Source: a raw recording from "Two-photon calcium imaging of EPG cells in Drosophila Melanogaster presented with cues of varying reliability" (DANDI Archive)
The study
The authors image EPG (head-direction, or compass) neurons in head-fixed Drosophila walking on an air-supported ball, and ask how cue reliability shapes the head-direction signal and how cues are combined and learned.

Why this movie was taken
It is one of many recordings, an excerpt not chosen for what it shows. Adult female, fly 60, 60D05/GCaMP7f; brighter means more calcium, a proxy for activity. The protocerebral bridge runs across the frame; each half maps the full circle of directions. Top: fluorescence. Bottom: same view, rise above each pixel's 20th percentile in this clip; leftover brain movement also shows there. Closed loop: the cue moves with the fly's turns. Wind alone until 19.8 s (end of a 589 s block), then bright stripe alone. Heading on the ball (not in the picture), cumulative degrees: 0 at 0 s, -140 at 9 s, -102 at 15 s, -304 at 30 s, -657 at 45 s, -739 at 58.5 s. 183 frames over 59.47 s (about 0.33 s each), each averaging 3 volumes and 12 planes, so depth is lost; motion-corrected, smoothed, fixed contrast; bleaching uncorrected. Orientation may be rotated or mirrored; scale not recorded.

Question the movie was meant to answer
How is EPG activity distributed along the bridge over time, and how does it relate to the fly's turning and to the change of cue?

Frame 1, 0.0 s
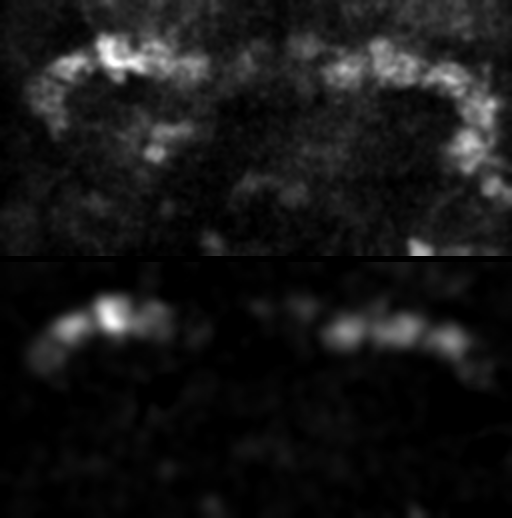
EPG neurons carry the fly's internal compass. Each samples one sector of the ellipsoid body with its dendrites and sends an axon to one glomerulus of the protocerebral bridge, so the ring of directions is laid out once along each half. From other work, recurrent excitation and broad inhibition (including Δ7 neurons in the bridge) confine activity to one bump. PEN neurons shift it as the fly turns, and ring neurons anchor it to visual and wind cues through plastic inhibitory synapses. The experiment removes a long-experienced wind cue and substitutes a stripe, testing whether the bump keeps tracking turns and how it settles on the new cue.

The compass now holds a single heading under wind, expressed as two matching bumps. On one side GCaMP7f rises most in a glomerulus midway along the arm and falls off in its neighbours. On the other, about three adjacent glomeruli share a weaker, broader rise, perhaps from uneven expression or depth averaging. The far lateral glomeruli of that second side are bright in raw fluorescence yet barely above their baseline, so they probably reflect strong labelling rather than current activity. Glomeruli near the midline are comparatively quiet, consistent with inhibition outside the bump.

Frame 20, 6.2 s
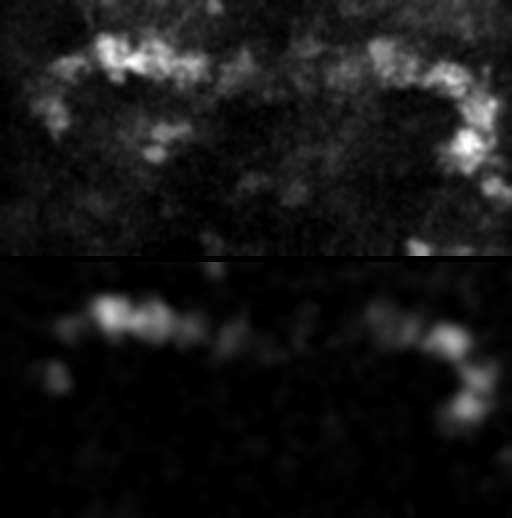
The compass holds one heading for about five seconds, wavering briefly, then begins to update. By 6.2 s both bumps have moved the same way along the bridge, as expected from two repeated maps of one circle. In one arm the glomerulus lateral to the shoulder fades and those toward the midline are recruited, with the shoulder still the peak. In the other, the medial glomeruli fall quiet while the far lateral ones rise. Most of this shift of one to two glomeruli (about 65°) occurs within the last second, so it looks like a rotation rather than drift. The fly's heading supports this: it stays within 20° of its start until 4.5 s (-13°) and reaches -64° at 6.0 s, so turn and bump agree in direction, size and time. Asymmetric PEN input probably drives the step.

A faint spot at the first arm's lateral end may be the bump's leading edge wrapping around the circular map. Smaller excursions at 1.0 and 3.3 s reversed. The far lateral glomeruli, quiet earlier despite bright labelling, are evidently responsive and were simply outside the bump.

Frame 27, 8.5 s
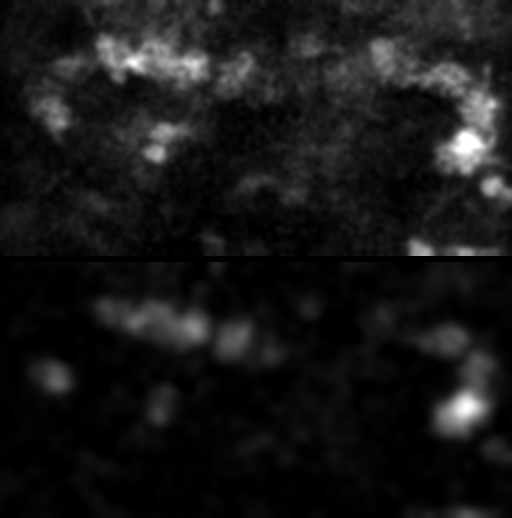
The compass pauses, then rotates again in the same direction. Until about 7.2 s the bump holds or edges slightly back: the peak in the first arm sharpens on its lateral side and the spot at that arm's lateral end fades. Activity then slides toward the midline in this arm and concentrates in the far lateral glomeruli of the other, moving about two glomeruli (roughly 100°) by 8.5 s, mostly after 7.8 s. The fly is turning the same way, from -75° at 7.5 s to -140° at 9 s, so PEN input probably pushes the bump. The compass moves further than the fly's own turn of 65°, so it may be starting to run ahead of heading under wind.

The lateral spot returns as the bump advances, which strengthens the wrap-around reading: the two ends of each arm represent neighbouring directions. The first arm's bump is now broad and dim, probably because a moving bump is smeared by frame averaging and slow GCaMP7f decay. The spot below that arm lies outside the bridge, so it may be a labelled neurite or brain movement rather than bump activity.

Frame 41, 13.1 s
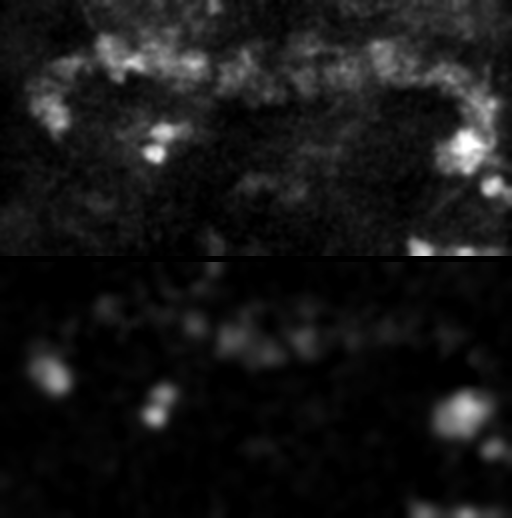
The compass swings back and forth near the end of its bridge map, finishing slightly further along than before. By 10.1 s EPG activity has left the first arm's shoulder for its medial and far lateral ends, while in the other arm only the far lateral glomeruli stay strong. By 11.4 s both bumps have stepped back: the shoulder and the second arm's neighbouring glomeruli recover as the lateral spot dims. Between 12.4 and 13.1 s they advance again, faintly reaching glomeruli around the midline, as expected if the second bump is wrapping too.

Both swings have a counterpart in the fly's turning. Heading reverses from -140° at 9 s to about -72° at 10.5-12 s, and the bump slips back by some 70°, roughly a second late. Heading then returns to -140° by 13.5 s as the bump advances again, so turning explains this second advance better than drift does. But the bump has already run ahead: it lies about 80-130° beyond heading through this interval, after matching it within 20° until 7.5 s. A high gain, weak wind anchoring or a spontaneous slip could have opened this gap.

The paired spots below the first arm brighten through both directions of movement, so they do not follow each step, though a slow response to this bump position would look the same. Other off-bridge spots also rise, so brain movement in depth or a shared activity change remains possible.

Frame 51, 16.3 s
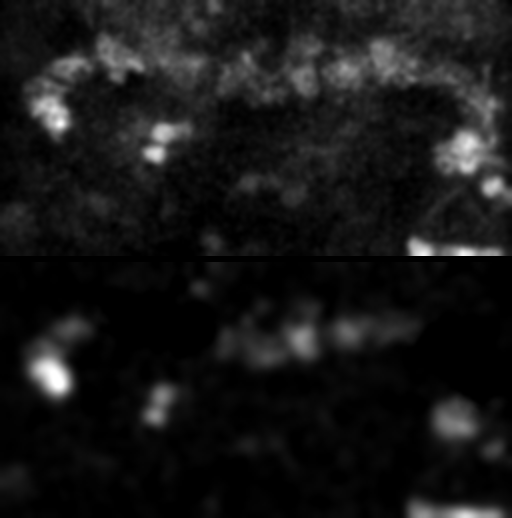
The compass carries most of its activity across the seam of its map, off one end of each arm and onto the other. At 13.7 s EPG activity briefly reaches further into the second arm's medial glomeruli. It then edges back and largely holds until 15.7 s, with that arm's far lateral glomeruli still strong. By 16.3 s those lateral glomeruli have dimmed, though not emptied, while the medial ones rise out to mid-arm. In the first arm the lateral end becomes the brightest part of the bridge and its inward neighbour joins in, as the shoulder stays silent. This coordinated handover fits one bump rotating on a ring, and is hard to explain by brain movement.

The hold is not a still fly: heading reverses by 38° between 13.5 and 15 s (-140° to -102°) and the bump does not follow, so the gap between compass and heading widens again to about 130°. The late step does match a turn, heading moving 36° in the negative direction by 16.5 s and the bump about 30°. Wind is still present, so the cue switch cannot be the cause. The spots below the first arm barely change as the bump crosses the seam.

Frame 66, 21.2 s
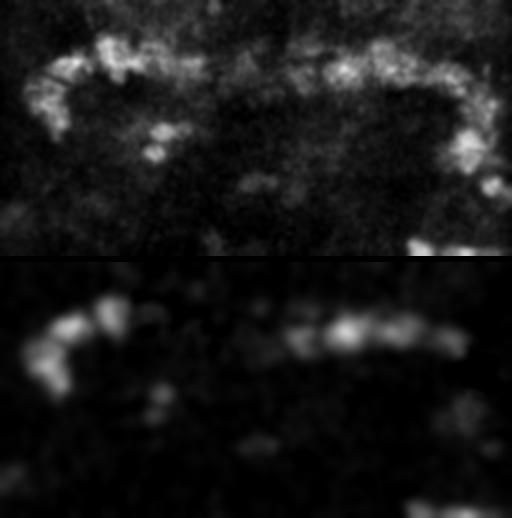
The compass rocks back and then rotates forward through the cue switch, with no visible jump. By 18.0 s activity has retreated: the second arm's far lateral glomeruli brighten as its mid-arm dims, and the first arm narrows to its lateral end. From 19.0 s both bumps advance again, pausing for about a second around the switch. By 21.2 s EPG activity in the first arm spreads from the lateral end to the shoulder, while in the second it reaches along the outer arm as the far lateral end nearly falls quiet.

The fly's turning accounts for this, probably through PEN neurons. Heading moves 33° back between 16.5 and 18 s and the bump about 27° back. Heading then turns 48° forward by 19.5 s and the bump about 40°, before wind gives way to the stripe. From 19.5 to 21.0 s heading and bump both move a little over 20°, so the new cue adds no detectable shift in its first second.

Activity also grows: more glomeruli join and the overall bridge signal climbs from about 18.6 s to a peak at 20.3 s. The rise starts before the switch, so turning or walking may drive it, with the stripe perhaps adding to it. The bump's broad spread could reflect motion and slow GCaMP7f decay rather than weaker cue certainty.

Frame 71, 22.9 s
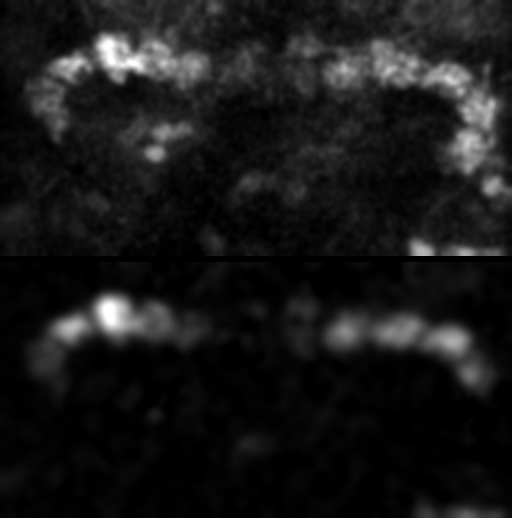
The compass keeps rotating in the same direction, now with the stripe as its only cue, and the bump advances by about one glomerulus in each arm. In the first arm the shoulder overtakes its lateral neighbour and peaks by about 22.2 s, then the glomeruli toward the midline join in as the lateral end fades. In the other arm the medial edge weakens while activity spreads outward around the bend. The handover is gradual, slower than the early steps, and the fly's turn does not explain it: between 21.0 and 22.5 s the bump moves nearly 50° while heading changes by only 9° (-178° to -187°). A slow pull from the stripe through ring-neuron input would produce this, and so would drift. A large, abrupt reset onto the new cue is not seen.

The bump is back at the part of the map it occupied at 0 s, so it has travelled almost a full circle while the fly has turned only about half of one. The compass is therefore about 160° ahead of heading, most of it gained under wind by 10.5 s.

The spots below the first arm fade as the bump leaves the seam and its shoulder brightens, which would fit a response tied to other bump positions.

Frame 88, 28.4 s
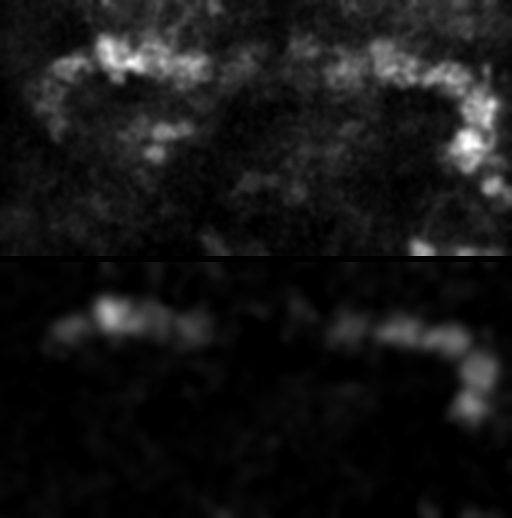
The compass slows under the stripe, creeping forward by about a glomerulus with a weaker, wavering bump. The first arm's shoulder remains the peak throughout, but its GCaMP7f signal drops sharply between 23.9 and 24.8 s and only partly recovers. In the other arm, the two far lateral glomeruli join the bump over the same second. The medial glomeruli of the first arm dim rather than rise at that moment, so this step is not a clean rotation and may include an amplitude change or brain movement in depth. By 26.5 s both arms do shift forward together, then edge back at 27.4 s and forward again by 28.4 s.

The fly has not stopped turning. Heading moves steadily from -213° at 24 s to -276° at 28.5 s, while the bump advances only some 40°. The compass thus gives back part of the lead it had over heading, as weak correction by the stripe or a gain below one would do. Slower turning is therefore a poor explanation for the lower amplitude; weaker drive, slower forward walking or depth movement remain possible, and these frames cannot separate them.

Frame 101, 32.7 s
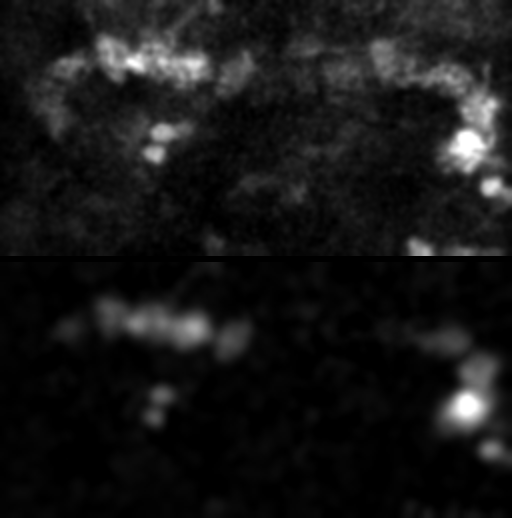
The compass wavers for about two seconds, then rotates forward again, leaving the near-hold on its earlier heading. Both bumps edge forward by 29.1 s but slip back by 30.7 s. By 31.4 s the second arm's far lateral glomeruli have risen steeply while its medial ones weaken. After a brief backstep at 32.3 s, the first arm's peak passes from the shoulder toward the midline and recruits the next medial glomerulus by 32.7 s. The direction and size suit the fly's turning, which speeds up from -304° at 30 s to -405° at 33 s, probably acting through PEN input. This nearly repeats the arrangement seen under wind around 8.5 s, so the same ring order survives under the stripe.

The far lateral peak outshines its partner, probably because rises are not normalised and those glomeruli are strongly labelled.

The spots below the first arm and one beyond the second brighten with this step. They may be heading-tuned neurites, though depth movement remains possible.

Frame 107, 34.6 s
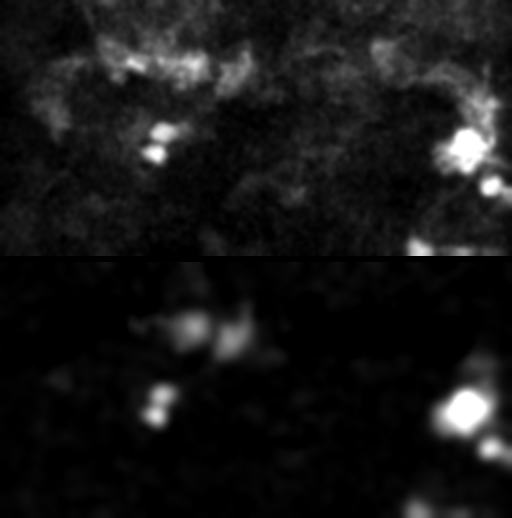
The compass keeps rotating forward under the stripe, in a quick step, a hold and a second step that together shift the bump by about one glomerulus. By 33.0 s the first arm's shoulder has fallen nearly silent, leaving activity in the glomeruli toward the midline, while the second arm's bend dims and its far lateral end rises to the display limit. The bump then holds and slips back slightly at 34.0 s, when the bend recovers. By 34.6 s it has moved on, so the first arm's peak is shared with its more medial neighbour.

The direction fits the negative turning toward -657° at 45 s, probably through PEN input, and the small advance suggests that most of that turn is still to come. The first arm's lateral end is barely above baseline, so wrapping has hardly begun.

The off-bridge spots brighten, including one well below the second arm, without dipping at the backstep. Slow heading-tuned calcium or depth movement could explain this.

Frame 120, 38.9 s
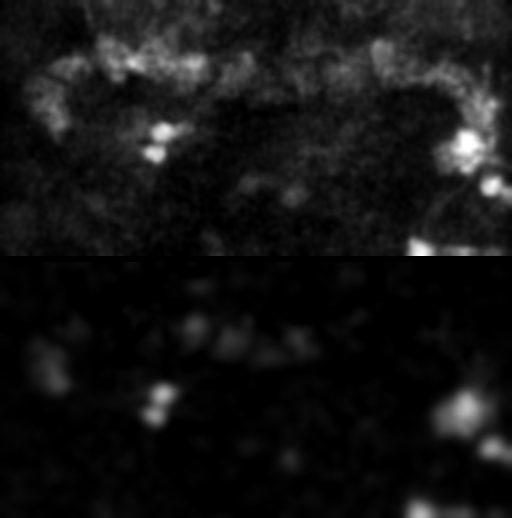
The compass rocks around the seam of its bridge map, and its bump weakens and spreads with little net advance. EPG activity steps toward the first arm's medial glomeruli at 35.3 s, then slips back by 35.9 s as the second arm's bend recovers. By 36.6 s the first arm's lateral end lights up, activity reaches faintly across the midline glomeruli, and the second arm's far lateral peak drops below the display limit. After partial retreat at 37.6 s, a similar wrapped pattern returns by 38.9 s, dimmer still.

Because the ends of each arm represent neighbouring directions, this is probably one broad bump straddling the seam, not two competing headings. The fly keeps turning meanwhile, by about 80° from 34.5 to 39 s (-424° to -507°), while the bump advances only some 40°. The compass therefore under-rotates, and its lead over heading shrinks to about 60°. A weak bump that PEN input moves poorly would behave this way, as would a slow correction by the stripe; these frames cannot separate them.

The spots below the first arm peak near 35.3 s and then dim by roughly a fifth, less than the bump itself fades. That is compatible with slow heading tuning, since the bump has barely moved.

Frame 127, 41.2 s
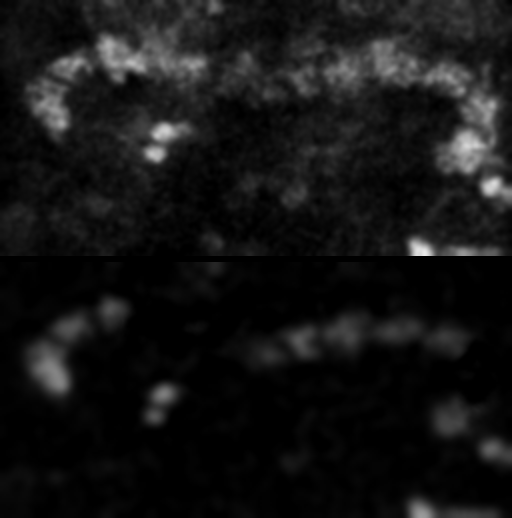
The compass now crosses the seam of its map under the stripe, resolving the broad, wavering bump into forward rotation. Up to about 40.5 s the crossing is gradual: EPG activity builds in the first arm's lateral end and its neighbour while that arm's medial glomeruli fade, and the second arm's activity moves from the midline outward. By 40.8 s, within about a frame, the second arm's far lateral glomeruli fall steeply as its outer glomeruli rise and the first arm's activity reaches the shoulder. This handover supports one bump straddling the seam rather than two competing headings.

The direction matches the negative turn toward -657° at 45 s, so PEN input probably drives the step, with inhibition silencing the glomeruli left behind. The second arm's bump spans about five glomeruli, partly perhaps through motion smear and lingering calcium.

The spots below the first arm dim modestly, so slow heading-related calcium in them remains possible.

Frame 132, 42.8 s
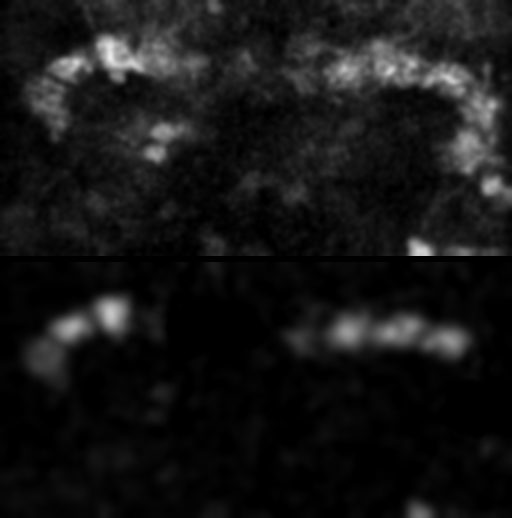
The compass keeps rotating smoothly in the same direction, and its bump becomes stronger and tighter after crossing the seam. In the first arm the EPG peak passes from the lateral end to its inward neighbour by about 42.2 s, then to the shoulder by 42.8 s. In the second, the glomeruli nearest the midline fade, three outer ones brighten, and the far lateral residue is gone by about 42.2 s. Restored local excitation and inhibition could explain the sharpening, but so could decay of calcium left by the fast crossing.

The bump has returned to the place it held near 22.5 s, completing one circle under the stripe. It is still about two glomeruli short of its 30 s position. The fly's own turning since 22.5 s is about -420° (-187° to roughly -607°), so over this circle the compass has moved with a gain somewhat below one. Its lead over heading has shrunk from about 160° to 90°, which slow anchoring to the stripe or an under-reading integrator could both produce.

The spots below the first arm and beyond the second fade together while the bump strengthens. The first pair also faded as the shoulder rose near 22 s, which favours slow heading tuning, though depth movement remains possible.

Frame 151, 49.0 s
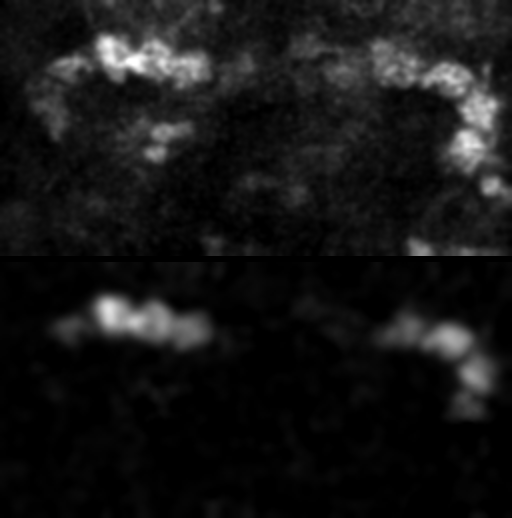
The compass holds one position for about five seconds under the stripe, then steps forward quickly. Until 48.0 s the first arm's shoulder stays the EPG peak, stronger than at 42.8 s. Small excursions, forward by 44.4 s and back by 47.1 s, stay within about a glomerulus. By 49.0 s the first arm's lateral end falls silent and its two glomeruli medial to the shoulder rise. The second arm loses its medial activity and recruits the bend, so both bumps move one to two glomeruli together.

The hold is not matched by a still fly: heading goes from -626° at 43.5 s to -693° at 48 s while the bump advances under 15°. The held position is the one used at 0-5 s and near 23 s, and by 48 s the compass lies only about 25° ahead of heading. Stripe anchoring could pin the bump here, or self-motion integration may be under-reading a slow turn.

The step then takes the bump to its 30 s position. It has the direction of a 54° turn between 48 and 49.5 s and probably reflects PEN drive. The stronger bump than between 25 and 28 s near this position could mean firmer stripe anchoring, faster walking or a change in imaging depth.

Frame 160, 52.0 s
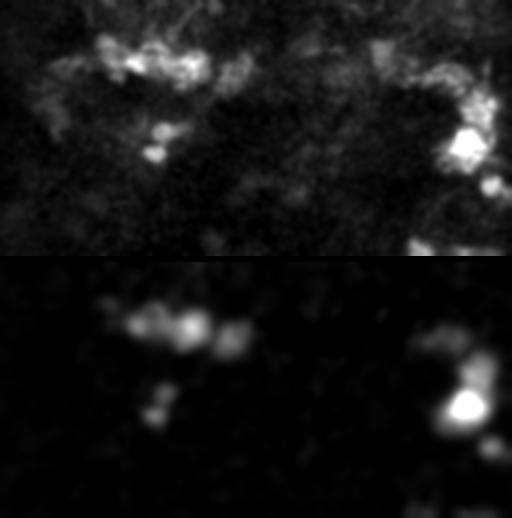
The compass advances in a stuttering way under the stripe, stepping forward and slipping back twice before a firmer step by 52.0 s. EPG activity in the second arm's far lateral glomeruli rises steeply at 49.3 s, relaxes at 50.0 s, rises again at 50.3 s and sags to a low at 51.3 s, after a frame at 51.0 s in which the whole bump is weak. From 51.6 s it climbs to the display limit while the bend dims. Over the same second the first arm's shoulder falls nearly silent, and its peak moves toward the midline and recruits the next glomerulus.

Since 45 s the bump has advanced about three glomeruli, roughly 140° at 45° each, while heading has changed by only about -70°, so the compass has run ahead again, mostly in the step near 49 s. The larger swing does follow the fly: heading turns back by 34° between 49.5 and 51 s (-747° to -713°) and forward to -730° by 52.5 s, as the bump slips back and advances. The brief dip at 50.0 s is too fast for the heading record to test, so noisy integration remains possible there.

The spots below the first arm and beyond the second brighten again at this bump position, as around 32.7 s, favouring slow heading tuning, though they barely dip at the backsteps and depth movement remains possible.

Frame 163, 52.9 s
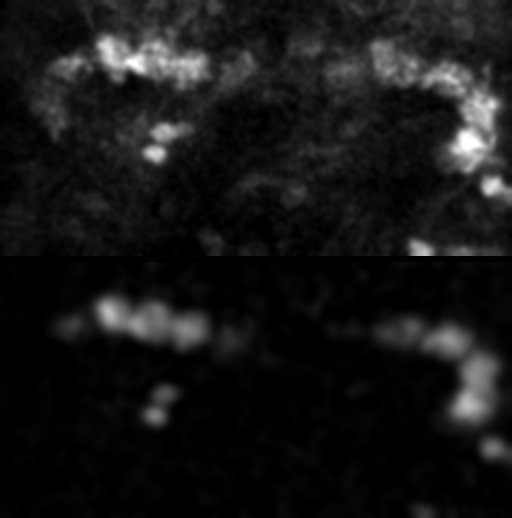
The compass reverses, rotating back by about one glomerulus in under a second, with the stripe still its only cue. At 52.3 s the first arm's shoulder begins to recover. By 52.9 s it is that arm's peak, its lateral neighbour is faintly active and the most medial member of the bump has almost gone. In the second arm the far lateral glomeruli drop from the display limit to near the level of the bend, while the outer arm brightens toward the midline. Because glomeruli rise on one side as they fall on the other in both arms, this is rotation, not fading or depth movement.

A brief positive turn acting through PEN neurons is the likeliest cause, though drift or a pull toward the stripe is possible. Heading is nearly steady around this time (-730° at 52.5 s, -724° at 54 s), so any such turn must be small or quickly undone between samples. The broad profile probably includes lingering calcium in glomeruli just left.

The off-bridge spots dim by only about a tenth, so any heading tuning must be slow.

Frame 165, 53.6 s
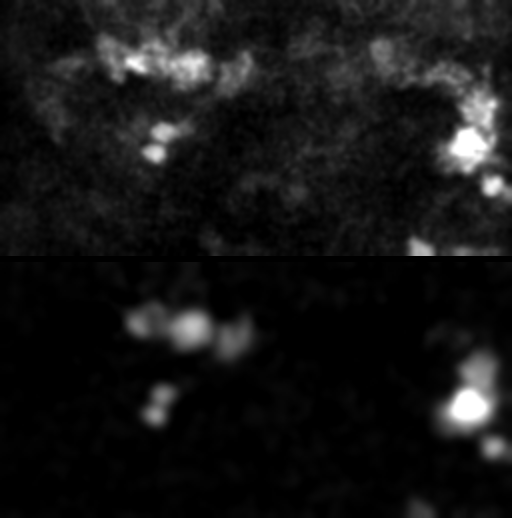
The compass undoes its brief reversal, rotating forward by about one glomerulus and regaining roughly its position at 52.0 s. Most of the step is over by 53.3 s: the first arm's shoulder goes from its peak to nearly silent while the peak passes toward the midline and the next medial glomerulus is recruited. In the second arm, the far lateral glomeruli climb back to the display limit as the outer arm dims, and by 53.6 s only they and the bend remain clearly active. The matched shift in both arms again indicates rotation, now ending in a narrower bump.

A quick turn one way and back, relayed by PEN neurons, is the likeliest cause, though a noisy excursion pulled back by stripe-driven ring-neuron input would look the same. Because the shoulder empties within about a frame, lingering calcium probably explains less of the broad 52.9 s profile than I suggested; averaging over a moving bump fits better.

The off-bridge spots again hardly change.

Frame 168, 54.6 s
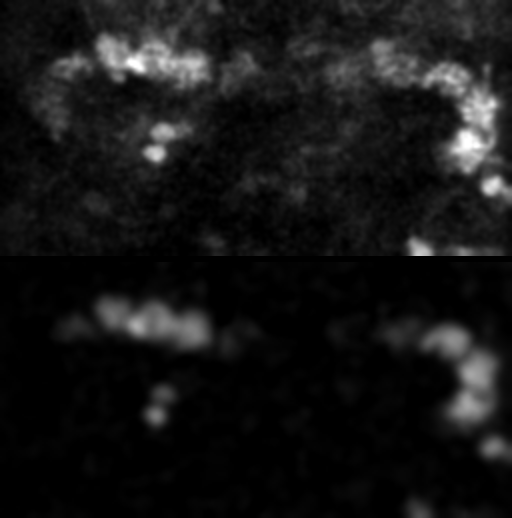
The compass rotates backward a second time, again by about one glomerulus, but in a steadier slide lasting the full second. In the first arm, EPG activity returns to the shoulder while the most medial member of the bump fades almost to baseline. In the second, the far lateral glomeruli fall progressively from the display limit to the level of the bend, and the outer arm rises in step. These opposite changes on the two flanks indicate rotation rather than an overall loss of activity.

The arrangement nearly matches 52.9 s, so the bump is rocking between two neighbouring positions. The fly probably makes small alternating turns relayed by PEN neurons, though noise around a stripe-anchored heading could do the same.

The bump is broad again despite moving slowly, so frame averaging explains less of this width than I suggested at 53.6 s; activity may truly be more widely shared here. The off-bridge spots barely change, apart from slight dimming of one below the first arm.

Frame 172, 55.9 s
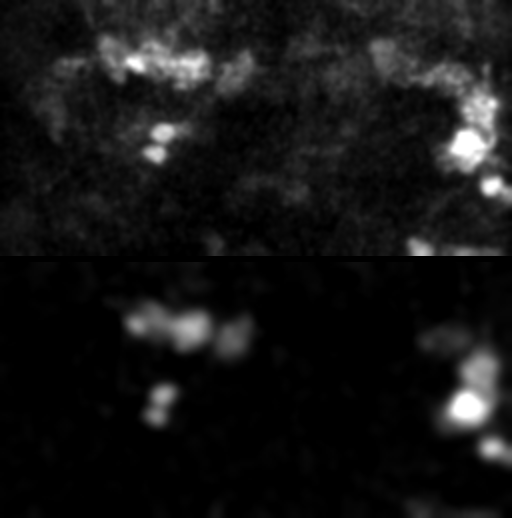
The compass reaches the far point of its second backward swing, then rotates forward by one to two glomeruli and holds. At 54.9 s EPG activity is still moving back: the first arm's shoulder becomes the peak, and the second arm's far lateral glomeruli dim as its outer arm brightens toward the midline. By 55.5 s the shoulder is nearly silent, the first arm's peak has passed toward the midline and recruited the next glomerulus, and the second arm's far lateral glomeruli are at the display limit. Little moves after that.

The bump has now returned close to its 52.0 and 53.6 s position after each excursion. The fly is probably turning away from and back to a heading through PEN-driven shifts, although stripe-driven ring-neuron input correcting noise would look similar.

The off-bridge spots dim at the backward extreme and brighten by 55.9 s, slightly after the bump arrives. Their response therefore looks less static than I reported, favouring slow heading-tuned calcium, though depth movement is not excluded.

